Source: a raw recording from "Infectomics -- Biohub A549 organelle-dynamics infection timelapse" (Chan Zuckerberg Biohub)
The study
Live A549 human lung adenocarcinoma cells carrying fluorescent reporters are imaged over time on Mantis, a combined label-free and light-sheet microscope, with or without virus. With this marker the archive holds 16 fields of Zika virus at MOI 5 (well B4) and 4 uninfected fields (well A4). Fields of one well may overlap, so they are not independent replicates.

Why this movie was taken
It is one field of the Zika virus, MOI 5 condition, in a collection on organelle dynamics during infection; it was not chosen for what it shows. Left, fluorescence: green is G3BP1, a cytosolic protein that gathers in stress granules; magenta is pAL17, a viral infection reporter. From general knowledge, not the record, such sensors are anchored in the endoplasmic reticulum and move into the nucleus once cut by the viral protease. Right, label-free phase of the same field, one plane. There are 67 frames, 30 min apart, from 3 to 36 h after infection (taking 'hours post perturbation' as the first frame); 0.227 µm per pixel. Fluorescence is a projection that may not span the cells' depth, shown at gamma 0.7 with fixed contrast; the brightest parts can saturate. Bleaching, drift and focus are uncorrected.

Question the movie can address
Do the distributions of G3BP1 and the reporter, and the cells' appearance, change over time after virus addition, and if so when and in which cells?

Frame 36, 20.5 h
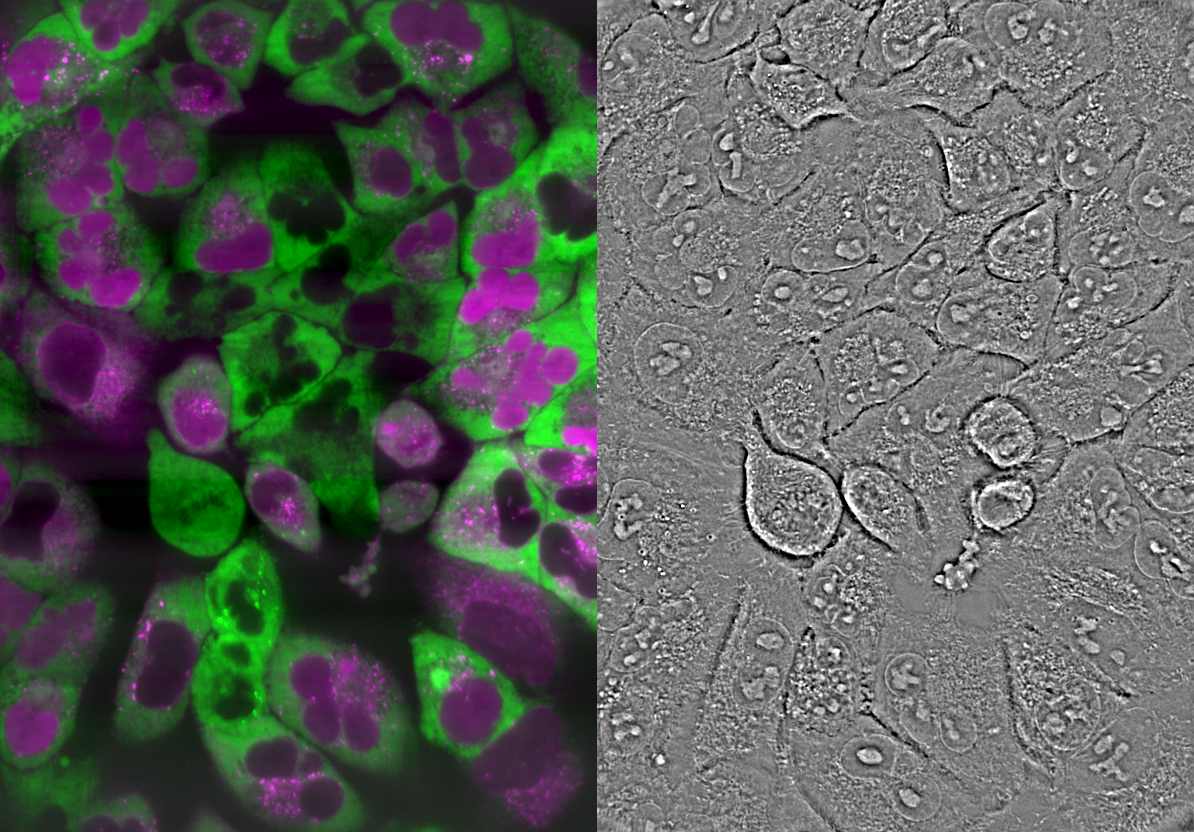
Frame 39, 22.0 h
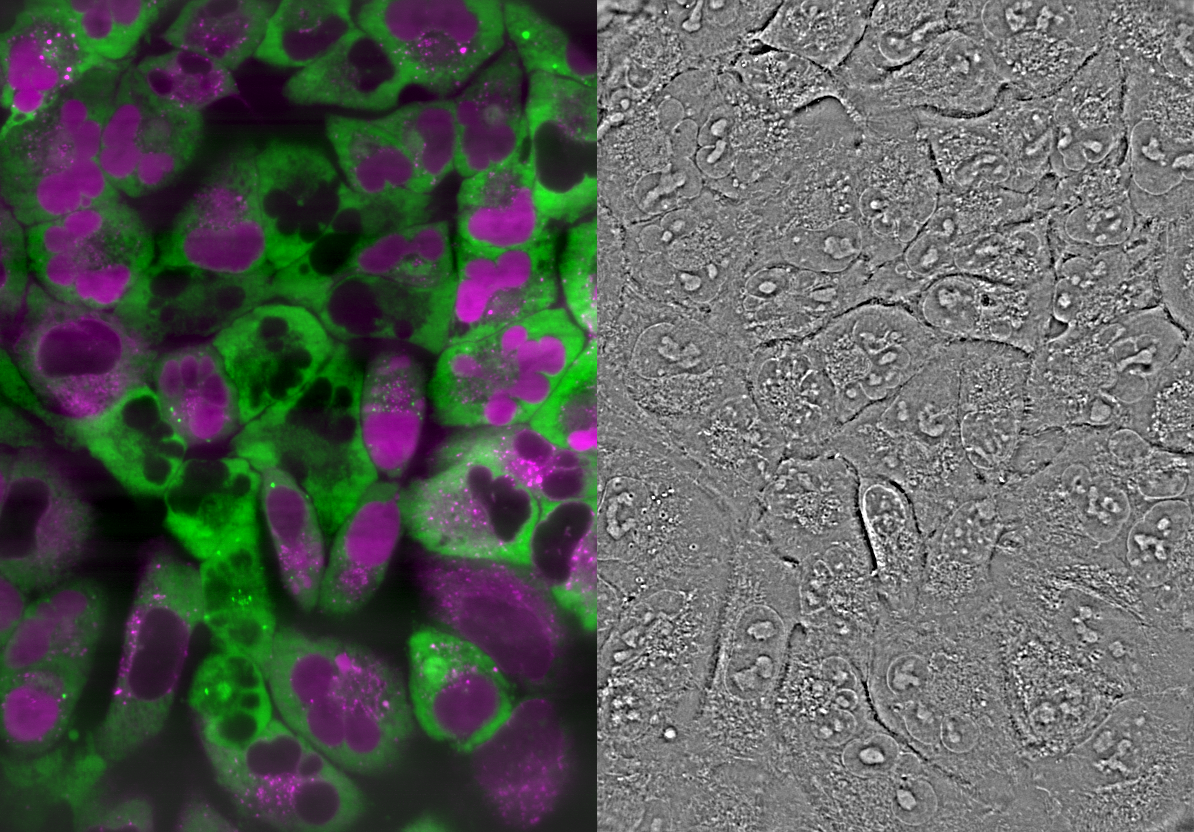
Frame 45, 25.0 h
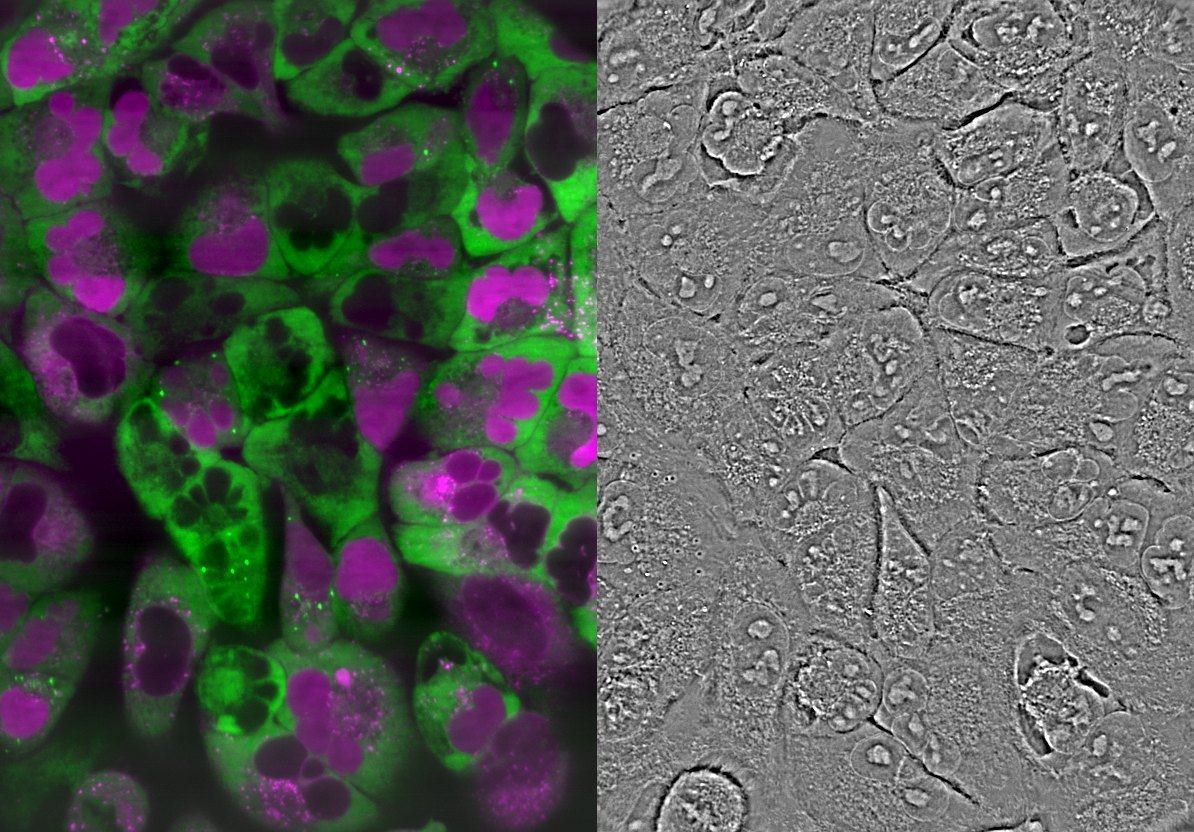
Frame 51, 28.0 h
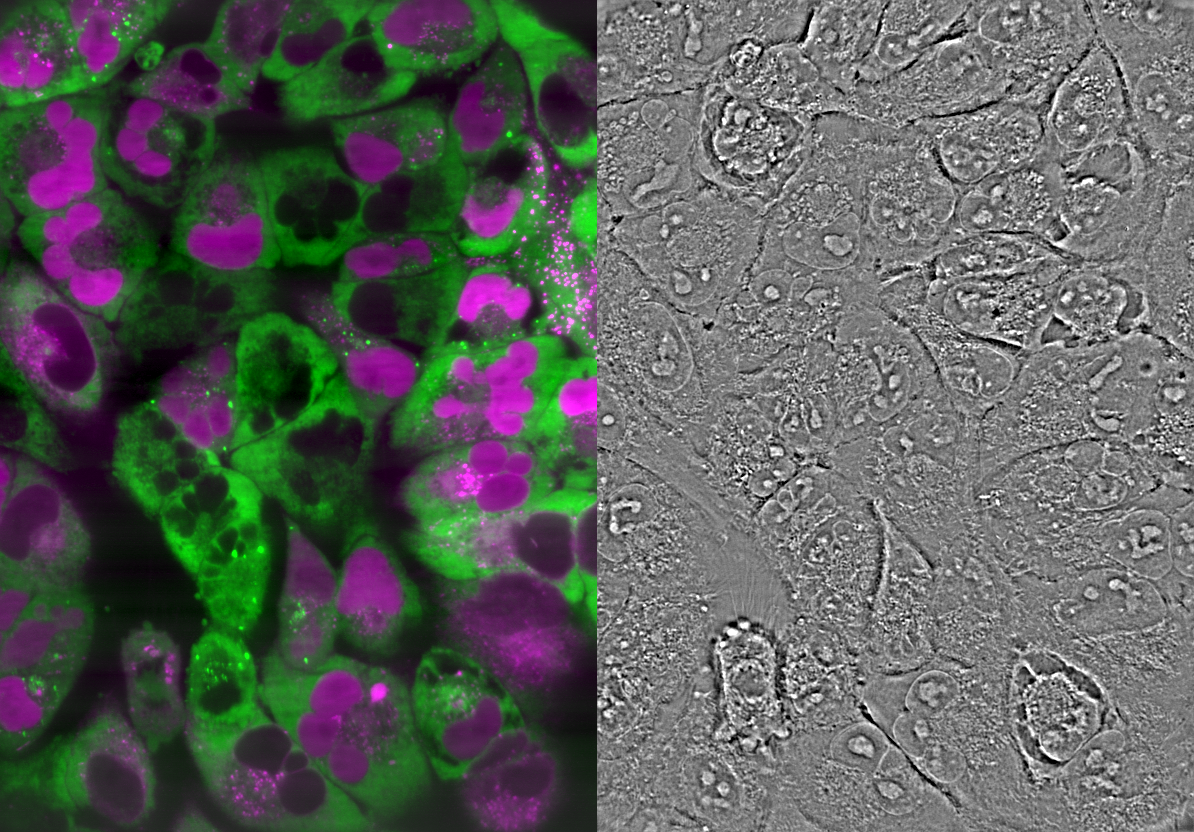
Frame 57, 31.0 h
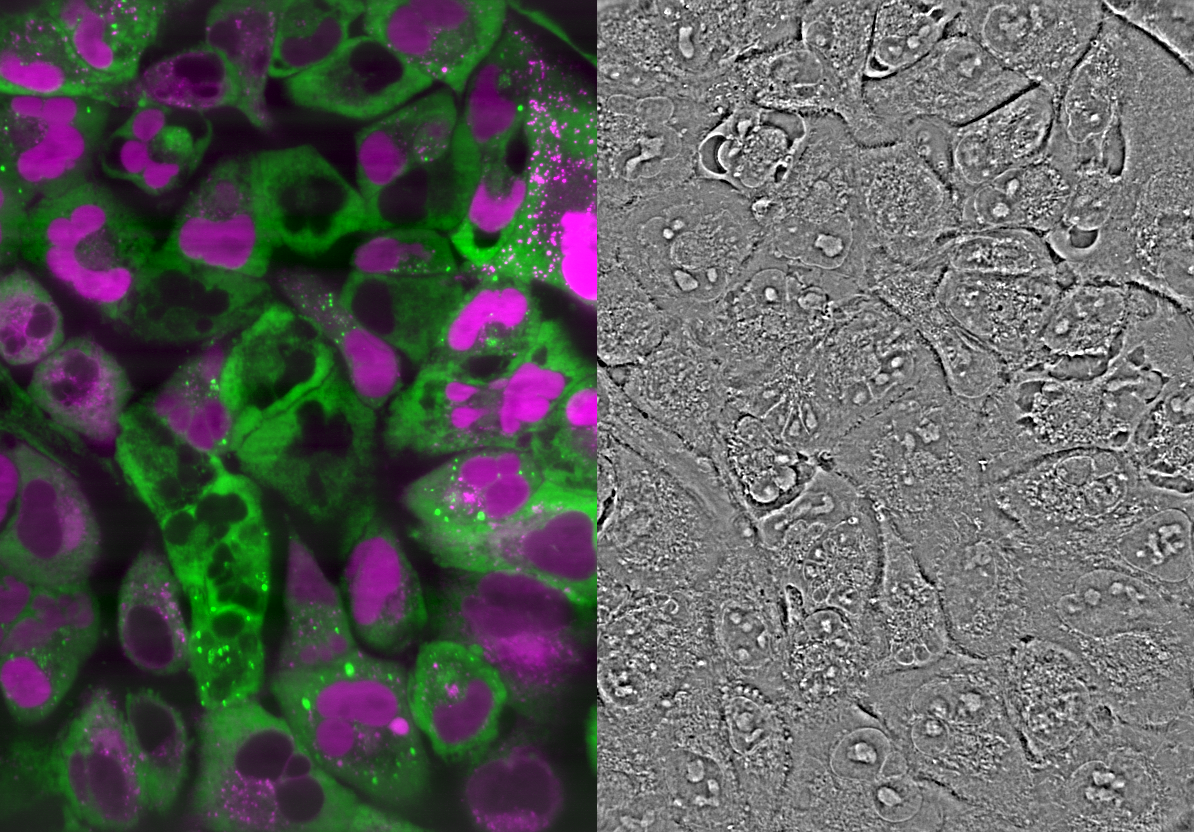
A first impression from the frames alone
After about 21 h, divisions seem confined to cells without strong nuclear pAL17. Two responders divide at 19-20.5 h. The later divisions noted (lower left at 25.5 and 28.5 h, left margin at 31 and about 34 h, upper centre at about 32 h, lower right at 36 h) are in cells whose nuclei were dim, or which carry little reporter. The brightest responders persist as undivided interphase cells for 10 h or more. Inference: cells may stop cycling once viral protease activity is established. Zika is known from other work to disturb the cell cycle. Part of this may be timing, since several responders had divided at 10-15 h and might not yet be due again.

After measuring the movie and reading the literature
Zika-reporter-positive cells still divide, perhaps less often
In three fields of one Zika-infected well, 4 of 16 late cell divisions came from cells whose nucleus was clearly lit by the infection sensor, although more than half of nuclei were lit, so lit cells can divide and perhaps do so less often, for reasons not tested.

Not tested: no cell was age-matched, no second infected well or cell-cycle marker was available, and in the two fields from which the claim was not drawn the shortfall is not significant (4 of 10 late divisions from responders, against about 60% of nuclei).

The question is whether Zika-infected cells stop dividing once the protease reporter has entered the nucleus. In the main movie the first reader's list holds: six divisions begin after 21 h, none from a nucleus with N:C above 1.5 and one from a weakly positive cell (N:C 1.33), while half to two thirds of nuclei were positive.

Two more infected fields refute 'confined'. In other3, a cell bright for at least five hours divides at about 31 h and both daughters regain bright nuclei within about an hour; another divides at about 26 h. In other5 one responder divides at about 21-22 h and another rounds into mitosis at 35.5 h, its completion unseen. In main, two bright-nucleus cells divided just before 21 h. So in these fields reporter translocation is not an absolute block.

A pooled shortfall remains: 4 of 16 late divisions came from nuclei with N:C above 1.5, against 57% of nuclei (rate ratio 0.25, P=0.010). With the uninfected range as cut-off it is 6 of 16 against 70% (ratio 0.26, P=0.008). Two other cut-offs gave 0.39-0.41 and P=0.08-0.10. Pooling includes the movie that suggested the idea. An apparent absence of division among the brightest nuclei did not survive comparison with a check. Uninfected fields kept dividing at about 0.023 per cell-hour against 0.0088 in infected fields, and dim cells in the infected well at about 0.015-0.018, but this compares one well with one well.

Cause and mechanism are untested. Recent division of responders, selection of slow-cycling cells into the bright class, missed non-rounding mitoses and chance all remain open. Projection blurs weak responders but would not create clearly bright dividing nuclei, because uninfected nuclei stay dark in the same projection.

No paper accompanies the record. The direction is expected: single-cell RNA sequencing found that cells with high dengue RNA lose markers of both cycle phases (PMC5826272), and Zika lowers proliferation in neural progenitors (PMC5180086), though unscheduled mitotic entry is also reported there (PMC9093132). What is left as new is modest: live counts of division by each A549 cell's reporter state, including reporter-positive cells that divide.

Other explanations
1. Cell-age/recency: responders divided early and are not yet due. FOR: several divided at 10-20 h, and no cell was age-matched. AGAINST: uninfected cells of mixed age still divide at ~0.023 per cell-hour after 21 h. Not excluded; about 0.3 as main cause.
2. Reverse selection: recently dividing or fast-cycling cells accumulate less nuclear reporter. FOR: nuclear signal starts again after mitosis. AGAINST: scored 0.5-4 h before division, and daughters of bright cells are bright again within about 1 h. About 0.15.
3. Small-number chance plus discovery bias: the main movie (0/6) suggested the claim and supplies much of the pooled deficit. Replication alone is not significant. About 0.2 for the responder-dim difference.
4. Dim cells are uninfected or late-infected and cycle normally. Compatible with the main explanation; their rate is close to control.
5. Reporter expression level: N:C partly corrects for this and gives similar ratios.
6. Detection: mitoses were found by phase rounding; flattened or crowded responders that barely round could be missed. Cytopathic shape may also hinder rounding. Not tested.
7. Infected-versus-control difference may be well-to-well density or handling: one well each.

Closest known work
NEAREST OPENED: PMC5826272 (matching passages): virus-inclusive single-cell RNA-seq of dengue/Zika in cultured cells. Late cells with high dengue RNA are negative for both G1-S and G2-M markers ('breakdown of normal cycling'); cell-cycle genes fall at 48 h. Same: infected single cells leave the cycle late. Differs: dengue for this point, transcripts, no live divisions. Left as new: only a live count of divisions by each cell's own Zika-reporter state in A549, and clear examples of reporter-positive cells dividing.
PMC5850402 (passages): ZIKV protease reporter in live A549 cells; nuclear translocation from 8-12.5 h, none in mock. Suggests use for mitosis; passages read score apoptosis, not division.
PMC5180086 (passages): ZIKV in neural progenitors; Ki-67 falls to about half, thymidine incorporation falls, live imaging of abnormal mitoses. Differs: cell type, no per-cell infection timing in passages read.
PMC9093132 (passages): ZIKV causes unscheduled mitotic entry in progenitors; opposite direction.
PMC9640912 (passages): dengue reporter live imaging; division search words matched no division data.
PMC9606669 (passages): background mention of growth arrest only.
PMC5133962 (not opened; abstract): says ZIKV induces cell-cycle arrest in neural progenitors.

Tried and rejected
Automatic nuclear segmentation from G3BP1 voids failed; hand seeds used. First pre-mitotic points included misplaced ones (overlays) and were re-centred by eye; population seeds were snapped, pre-mitotic ones not, so the two groups were not measured identically. Raw transient-phase peaks are mostly ruffles and debris; only hand-verified late divisions counted, unblinded. Candidate thresholds differed (12-15; highest in controls), which if anything undercounts control divisions. Field-overlap test: no confident overlap, but its positive control scored only 0.171 and other3/other5 scored 0.199, so uninformative. Claim that the brightest nuclei never divide: dropped, because a check disagrees. Early-window rates not verified, not used.
PROCESSING. Projection can mix cytoplasmic signal above or below into the nucleus, blurring weak responders (N:C ~1), but uninfected nuclei in the same projection stay dark, so it would not create the clear counterexamples. Gamma was inverted for measurement; saturation caps the brightest nuclei (main frame 57 maximum is 1.0). 30-min sampling could miss brief or flat mitoses; field edges cut some cells. Frame excerpting explains the first reader's view only in that one field of six events was seen.

